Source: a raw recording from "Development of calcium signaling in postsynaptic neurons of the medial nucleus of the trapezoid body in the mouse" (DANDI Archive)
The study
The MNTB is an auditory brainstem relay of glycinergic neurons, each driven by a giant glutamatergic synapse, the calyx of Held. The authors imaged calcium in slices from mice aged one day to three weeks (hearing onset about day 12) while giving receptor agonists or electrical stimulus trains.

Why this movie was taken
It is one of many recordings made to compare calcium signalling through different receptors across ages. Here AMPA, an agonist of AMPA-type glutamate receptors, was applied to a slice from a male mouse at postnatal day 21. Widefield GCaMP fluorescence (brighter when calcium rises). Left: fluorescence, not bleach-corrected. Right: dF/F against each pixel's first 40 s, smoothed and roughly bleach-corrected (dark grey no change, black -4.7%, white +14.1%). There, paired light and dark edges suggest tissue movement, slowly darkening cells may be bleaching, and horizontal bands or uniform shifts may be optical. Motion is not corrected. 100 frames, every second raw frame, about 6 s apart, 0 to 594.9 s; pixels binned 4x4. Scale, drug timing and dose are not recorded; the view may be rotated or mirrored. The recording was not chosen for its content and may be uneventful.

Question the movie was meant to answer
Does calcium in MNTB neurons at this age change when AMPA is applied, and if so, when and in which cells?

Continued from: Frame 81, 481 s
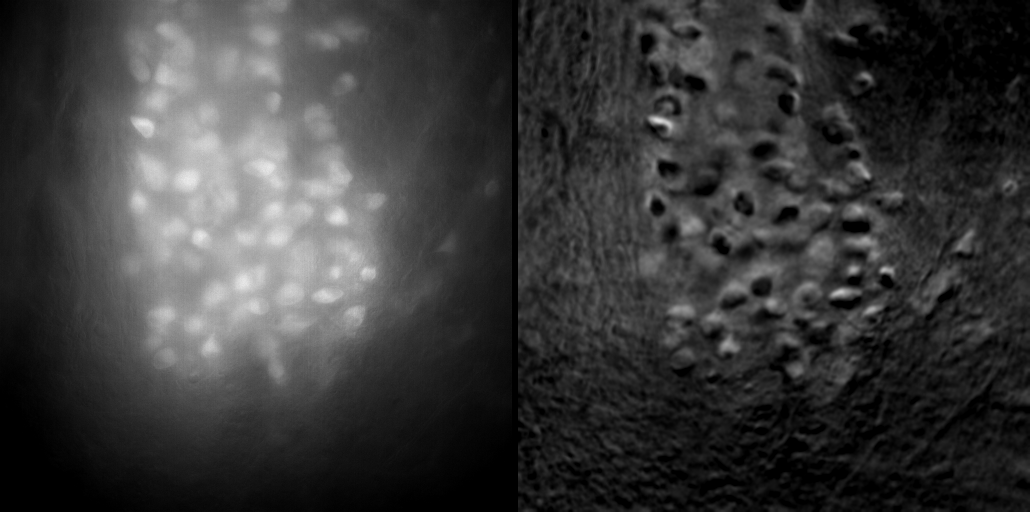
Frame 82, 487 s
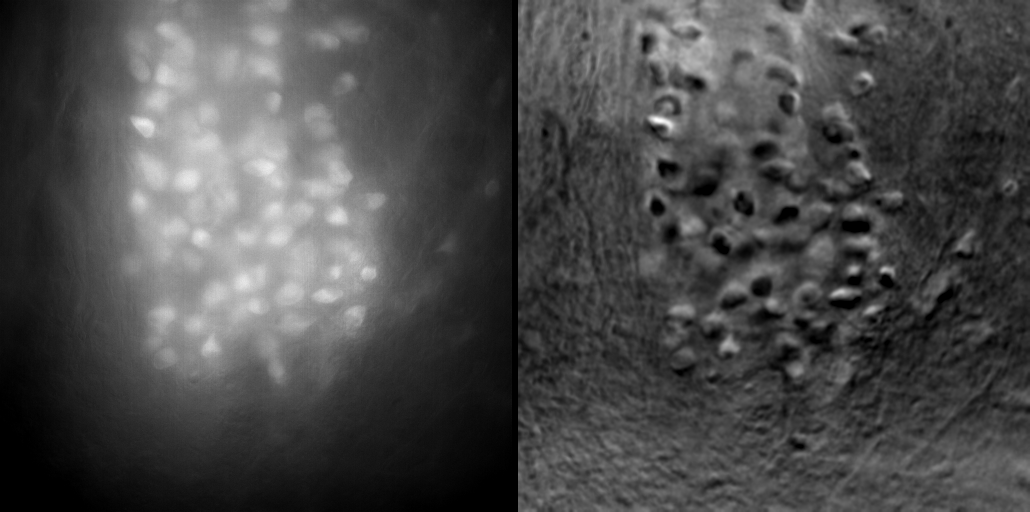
The MNTB neurons keep their calcium pattern through this step, with no soma newly recruited and none clearly recovering. The lower distal-corner somata, the distal-tip cell and the blurred late responder at the edge opposite the early responders keep their shapes and remain lighter than adjacent tissue. Cells near the distal end brighten together with their surroundings, so neither new calcium entry nor clearance can be read from them.

The cell-poor tissue beyond the distal end regains most of the signal it lost at 481 s, and a straight-edged lightening crosses both fibres and neurons at the proximal end. AMPA-driven calcium entry would not follow such a border or favour tissue with so few labelled cells, so recovery of illumination or detection is the likelier cause. The quick reversal supports the optical reading of the 481 s dimming and argues against bleaching for that abrupt drop. Dark-centred somata stay dark, probably still reflecting displacement, focus or slow bleaching.

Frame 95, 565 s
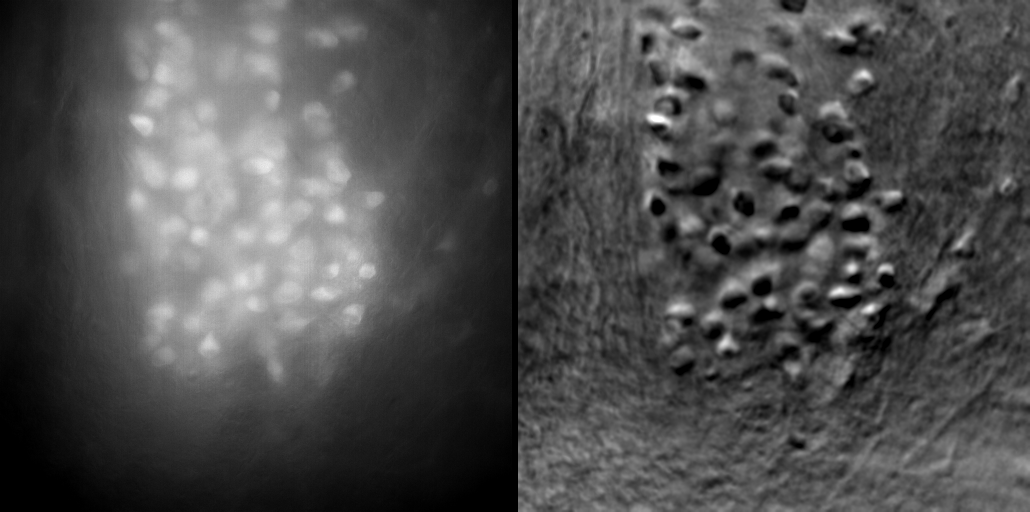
The MNTB is in a late plateau of weak signals with no clear new recruitment, while further tissue movement makes single-cell readings less reliable. From about 529 s, and more by 541–565 s, many somata and nearby fibres gain stronger paired edges, light toward the proximal end and dark on the other side. Somata in the fluorescence also sit slightly nearer that end and look softer in the proximal and middle nucleus, so the slice has drifted and lost some focus; AMPA-driven calcium entry would not shift cells.

The blurred soma in the distal half that had risen at about 210 s stands out again by 565 s without a sharp displacement edge. Slow calcium entry is possible, but its contrast grows in step with the drift and several other somata gain contrast at the same slow pace, so focus is the likelier cause. The late responder at the edge opposite the early responders is fainter, consistent with clearance. A soma beside the proximal nucleus changes from ring-like to more filled, probably through displacement.

The field-wide dimming at 529 s reverses by 541 s and is almost certainly optical. Most principal neurons still show no separable response.

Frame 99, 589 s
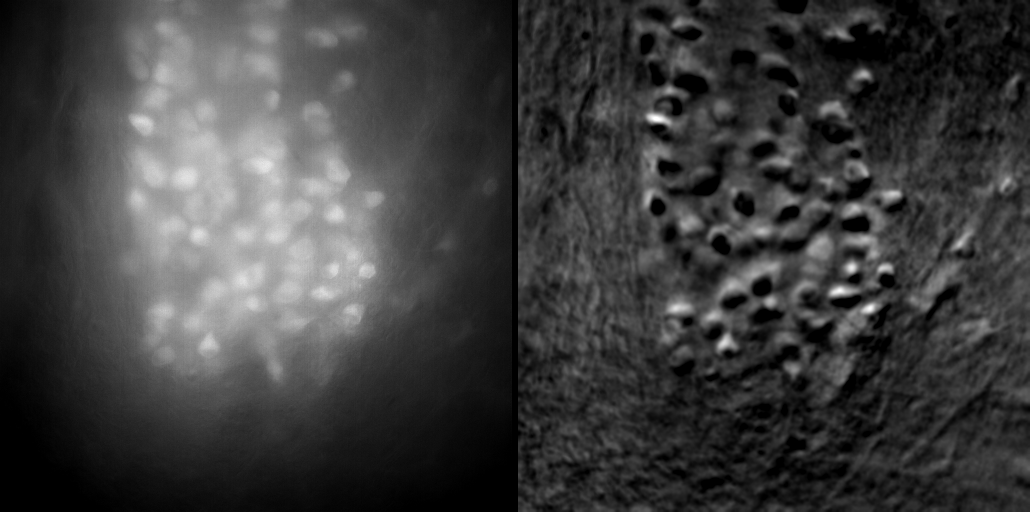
The MNTB neurons hold their pattern to nearly the end of the recording, with no soma newly recruited and no recovery that can be assigned to a particular cell. The blurred distal-half soma that stood out at 565 s stays light, with little further change. In the distal corner one responder has returned fully to its earlier level and another nearly so; the somata there that still look light have dark distal edges, as drift toward the proximal end would produce, so lasting calcium is not established.

The field dims progressively from about 577 s in the same straight bands at the proximal and distal ends, almost sparing the middle. Calcium clearance would differ from neuron to neuron, so this is not a late recovery.

Over the whole movie, a diffuse rise crossed the tissue from one flank at 168–198 s, and a second, centred on the nucleus, peaked near 300 s. Roughly 25 of about 65 resolvable somata, and about a dozen blurred or deeper sites, brightened separately at staggered times between 174 and about 395 s. Without recorded drug timing, AMPA remains the likely but unproven cause, and small responses in the majority could be hidden by haze and movement.

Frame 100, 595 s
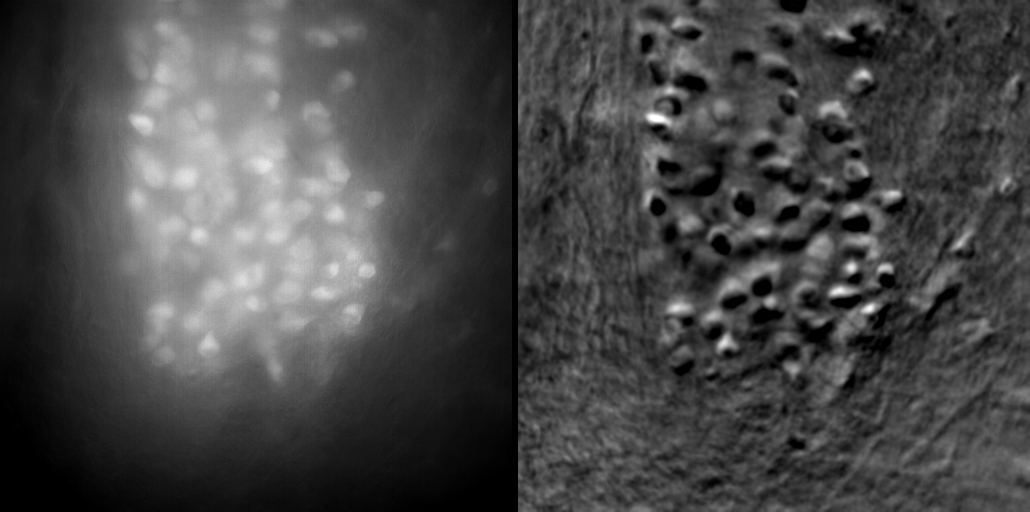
The MNTB neurons end the recording with their calcium pattern unchanged: over this last step no soma is recruited and none recovers. The blurred distal-half soma stays evenly light, which fits a small sustained calcium elevation or, more probably given the drift, a focus change, while neighbouring somata keep the same displacement edges.

The tissue at the proximal and distal ends regains part of the signal it had lost by 589 s, and within these bands neurons and fibres recover by the same fraction, while the middle of the nucleus and the fibres beside it barely change. AMPA-driven calcium entry should favour labelled somata, so illumination or detection is probably recovering. This quick reversal argues against bleaching or calcium clearance as the cause of the preceding dimming.

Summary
MNTB principal neurons normally turn glutamate release from the calyx of Held into precisely timed inhibition. Applied AMPA bypasses the calyx, and calcium can enter through calcium-permeable AMPA receptors or depolarization-opened calcium channels before pumps, buffers and mitochondria clear it. Until about 162 s the neurons gave no convincing calcium response; the changes mostly reflected drifting tissue and banded light fluctuations. From 168 s calcium probably rose in scattered cells on one flank and in the tissue around them, and a diffuse rise then crossed the field in about 12 s, from some 6% at that flank to 1.5% on the far side. MNTB somata joined one after another: two at 174 s, one at 180 s, and more at 204–216 s, while cells outside the nucleus recovered. A second diffuse rise, centred on the nucleus, peaked near 300 s at about 4%. Further somata joined until about 395 s, overlapping with recovery. Later changes were mostly recovery, drift, softer focus and light fluctuations. Roughly 25 of about 65 resolvable somata, plus about a dozen blurred or deeper sites, gave a separable rise. Some somata lost focus by about 294 s and the proximal and middle nucleus softened after about 400 s, so focus could explain some late "responses" and dark centres.

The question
The movie largely answers this: calcium probably rose, beginning at 168 s, first in cells and tissue on one flank and then in a large minority of MNTB neurons. The best evidence is at 168–228 s, when the tissue hardly moved until the last few frames: the cells outside the nucleus, a distal and an opposite-flank soma at 174 s, then the central soma, the distal-tip cell and the distal-corner pair by 204–216 s. The late onsets at 300–395 s are whole-soma steps in most cases but less certain, and the frames after 529 s are dominated by displacement. Attribution to AMPA remains unproven because drug timing is unrecorded. It is supported by other recordings of the dataset: in three of four other AMPA movies tissue-wide rises of about 15–40% begin at about 145–155 s, whereas a DHPG movie from the same mouse shows no such rise. The lack of a visible rise in the remaining neurons does not show that they failed to respond: out-of-focus haze, movement and approximate bleach correction could hide small changes.

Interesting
1. Cells and tissue on one flank brightened before most MNTB somata, and the rise spread from there. The drug could have arrived from that side, or the early cells could be periolivary neurons with higher excitability or more calcium-permeable AMPA receptors, or glia. I am confident of the order and direction, but not of the cells' identity or the cause. Post-recording immunolabelling, local AMPA puffs, reversed bath flow, tetrodotoxin and a selective blocker of calcium-permeable receptors would help.

2. MNTB somatic onsets were spread over more than three minutes, although the diffuse rise crossed the nucleus within seconds. That makes arrival at the surface a poor explanation on its own; deeper penetration or thresholds set by potassium currents, receptor desensitization or buffering could add the delay. I am confident for the early onsets and moderately sure for the late ones. Co-applied dye, two-photon imaging at several depths, cyclothiazide and low-threshold potassium-channel blockers could separate these causes.

3. The tissue moved and deformed repeatedly, and focus changed. Agonist-driven swelling could contribute to the larger drift after about 240 s, but smaller movement began by 30–48 s, before any clear calcium rise, and the DHPG recording also drifted and blurred, so settling or perfusion is at least as likely. My confidence in swelling is low. Vehicle controls, an AMPA-receptor antagonist and volumetric imaging with a calcium-insensitive fluorophore would test it.

